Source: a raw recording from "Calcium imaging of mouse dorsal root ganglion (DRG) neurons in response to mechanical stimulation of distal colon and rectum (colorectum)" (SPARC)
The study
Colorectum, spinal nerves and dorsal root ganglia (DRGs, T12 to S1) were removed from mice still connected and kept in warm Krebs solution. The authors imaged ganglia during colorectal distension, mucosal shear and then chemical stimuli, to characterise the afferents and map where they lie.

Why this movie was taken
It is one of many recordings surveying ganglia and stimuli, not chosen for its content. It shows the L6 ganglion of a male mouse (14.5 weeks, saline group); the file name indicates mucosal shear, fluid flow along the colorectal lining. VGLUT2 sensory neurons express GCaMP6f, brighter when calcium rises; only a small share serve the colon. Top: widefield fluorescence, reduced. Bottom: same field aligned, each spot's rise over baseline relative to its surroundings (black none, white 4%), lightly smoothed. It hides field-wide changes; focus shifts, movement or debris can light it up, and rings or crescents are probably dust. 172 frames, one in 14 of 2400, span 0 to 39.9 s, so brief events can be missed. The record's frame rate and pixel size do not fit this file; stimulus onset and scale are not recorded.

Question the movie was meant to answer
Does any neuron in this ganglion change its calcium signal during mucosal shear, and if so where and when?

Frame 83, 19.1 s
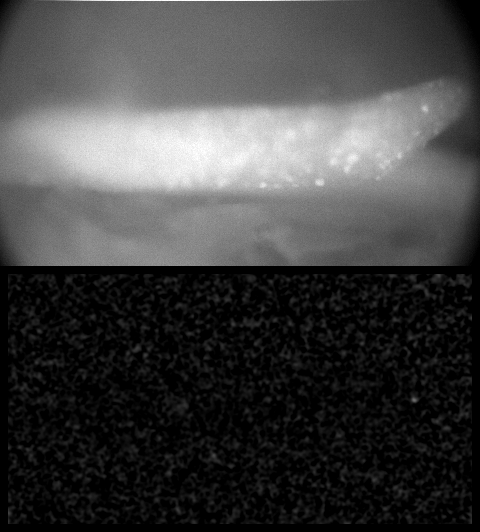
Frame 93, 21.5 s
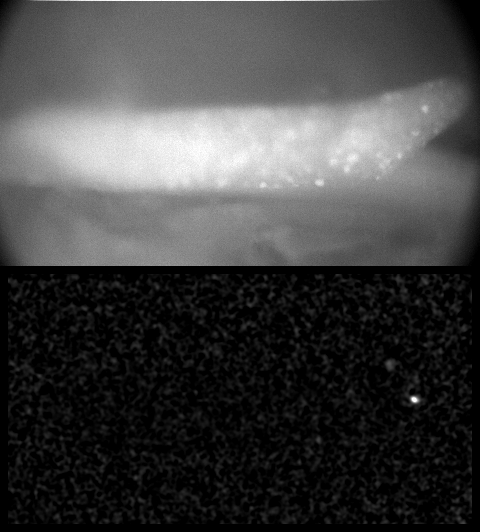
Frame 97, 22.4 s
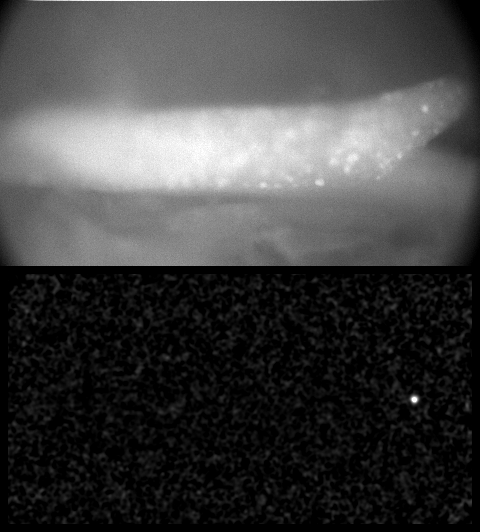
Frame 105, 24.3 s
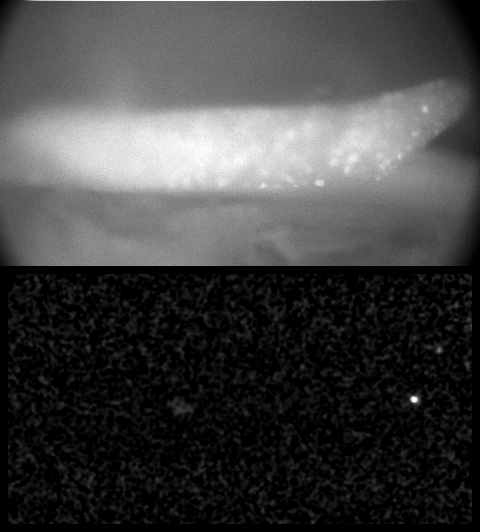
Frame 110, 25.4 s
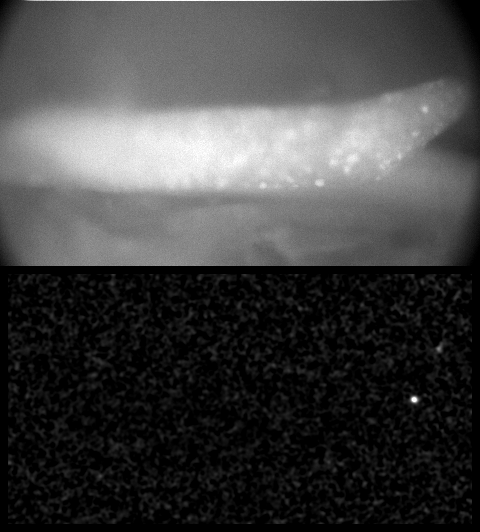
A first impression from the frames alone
One small neuron stays calcium-loaded for about 20 s, with a plateau and slow emptying. Frames: the signal climbs from about 18.7 s, reaches the map ceiling by about 20.1 s, holds a fluorescence plateau of about 6-8% until about 28 s, and leaves only a trace by 39 s. It stays in one soma-sized place while its neighbours are steady. Knowledge: GCaMP6f in these somata usually recovers within 1-2 s of a spike, so a rise this long needs continued firing or unusually slow clearance. Inference: it could be a slowly adapting afferent driven by ongoing shear. My notes say it was silent in a distension recording at the same plane, which would fit a mucosal, shear-selective afferent. Spontaneous tonic firing is equally open because no stimulus onset is recorded.

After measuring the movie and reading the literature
One gut-ganglion neuron glows for twenty seconds
One small nerve cell in a mouse sensory ganglion brightened slowly and stayed bright for about 20 seconds in one gut-flow recording, but other cells do this too, and neither the flow as its cause nor continued firing (rather than slow calcium clearance) could be shown.

One small neuron in the tapered end of this L6 ganglion stays bright for about 20 s, once, in one of six recordings. The reader's cause is not supported, and the test that would show continued firing came out negative.

What is seen: in the raw fluorescence the cell climbs from 18.7 s, holds about 10% above its local baseline from 22 to 28 s, then falls almost in a straight line until about 38 s. None of 300 random tissue spots exceeded 0.7%. The spot does not move, sits on a visible resting cell body, and ignores the tissue step at 23.8 s and the field dip at 33 s. The raw unaligned trace shows the same event, so map processing did not make it. Three other cells also become active later in this movie.

Is it unusual? Not in length. Of 38 other measurable responses in the six recordings, 14 last 10 s or more and 4 last at least as long; 7 of 16 under shear and 7 of 22 under distension.

Firing or slow clearance? Single-spike transients here last about 1.3 s and add up above 0.5 Hz. The slow climb, flat top and short first event favour continued firing. But the extra fluctuation that first looked like spikes is within chance once the null carries the same slow event (p 0.06-0.18), and one frame in 14 cannot resolve spikes. Long trains can leave plateaus in the decay. I lean to prolonged firing, at about even odds.

Driven by shear? Onset is not recorded. In 3 of 3 shear movies the largest tissue step after 5 s falls at 23.3-24.0 s, with an earlier shift near 1.4-1.9 s. If flow ran between them, the neuron waited about 15 s and outlasted the flow by about 12 s. The valve reading is inference: step directions differ and one step is small. In the one other shear movie where the soma is resolved it was silent, though its own event added there is easily recovered. It was also silent in both distension movies where it is resolved, while another cell rose 19% in the same-plane one. That silence fits a mucosal afferent but equally a neuron of another organ.

The nearest paper, PMC6513768, already explains raised signals by summed firing. The source paper describes shear-selective afferents but, in the text I read, no such plateau, and its 0.3-5 Hz filter would largely remove one (inference). What is left is one ordinary long signal with an unknown trigger.

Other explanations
1. A short strong burst followed by slow calcium clearance: about 30%. For: no residual spiking was shown; long spike trains can give a plateau in the decay (other indicator and cell type). Against: slow 4 s climb and flat top, near-straight fall.
2. Shear-selective, slowly adapting mucosal afferent driven by ongoing flow: about 12%. For: silent in 2 of 2 distension movies where it is resolved; in the same-plane one the largest 5.8 s average is 0.09% against 8.8% with its own event added, while another cell there reaches 19%. Against: late onset, outlasts the probable offset, silent in the 1 resolved shear repeat (largest 5.8 s average 0.46%, near the start of the movie; with the event added 9.7%, or 5.6% and 2.1% after 2 and 4 px blur). Mucosal afferents classically give brief bursts.
3. Neuron of another organ, or injury discharge: not separable from the best explanation, since nothing identifies A as a colon neuron.
4. Movement, focus, dust or display artefact: under 3%. Fixed centroid, steady ring, raw trace agrees.
5. Light from a neighbour: under 3%. B is 10 px away and active at another time.

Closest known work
Nearest: PMC6513768 (opened at passages): same preparation, 791 neurons, 29% of L6 colorectal afferents mucosal; GCaMP6f usually returns to baseline in 1-2 s, sums above 0.5 Hz, and the raised level follows firing rate beyond 4 Hz. Same: sustained firing gives a raised signal. Left as new: only one 20 s event of unknown trigger, which the passages I read do not describe.
PMC7991386 (opened in sections): same group; shear-responsive, distension-silent class. Differs: resolved low-rate spikes, no long plateau described.
PMC10501318 (opened at passages): in vivo sacral DRG GCaMP6f; excluded rare spontaneously active cells and cells that stayed active for the rest of the experiment after a stimulus. Similar events were set aside.
PMC6709205 (opened at passages): parvalbumin DRG neurons, GCaMP6s; more than 50 spikes can give a plateau in the decay. Differs in cell type, indicator and electrical stimulation.
PMC6288476 (opened at passages): review; mucosal afferents are silent at rest and give brief bursts to stroking, unlike this event.

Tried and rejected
Residual spiking from extra fluctuations: first accepted, then withdrawn when a null with the same slow event was used. Map saturation as source of the plateau: rejected, raw data show a flat top. Production by excerpting: one frame in 14 cannot create a 20 s rise seen in about 90 frames, but it hides spikes and fast onsets; averaging, alignment and the relative map are excluded by the raw unaligned trace. The 23.8 s step and the 33 s dip: rejected as causes. Chance: rejected, 0 of 300 spots. Blindness of the other movies: A's event added to each was recovered above the unmodified trace, least clearly in defocused lyr1_3. Signal near (415,128) in lyr1_2, lyr1_3 and lyr2_1: about 5 px from A while other cells match to about 1-2 px, so treated as another cell, not proved; if it were A, the silence in distension would fail. Flow ripple as a marker of flow duration: uninformative. Other animals: not opened, the five-movie limit was used on this ganglion.

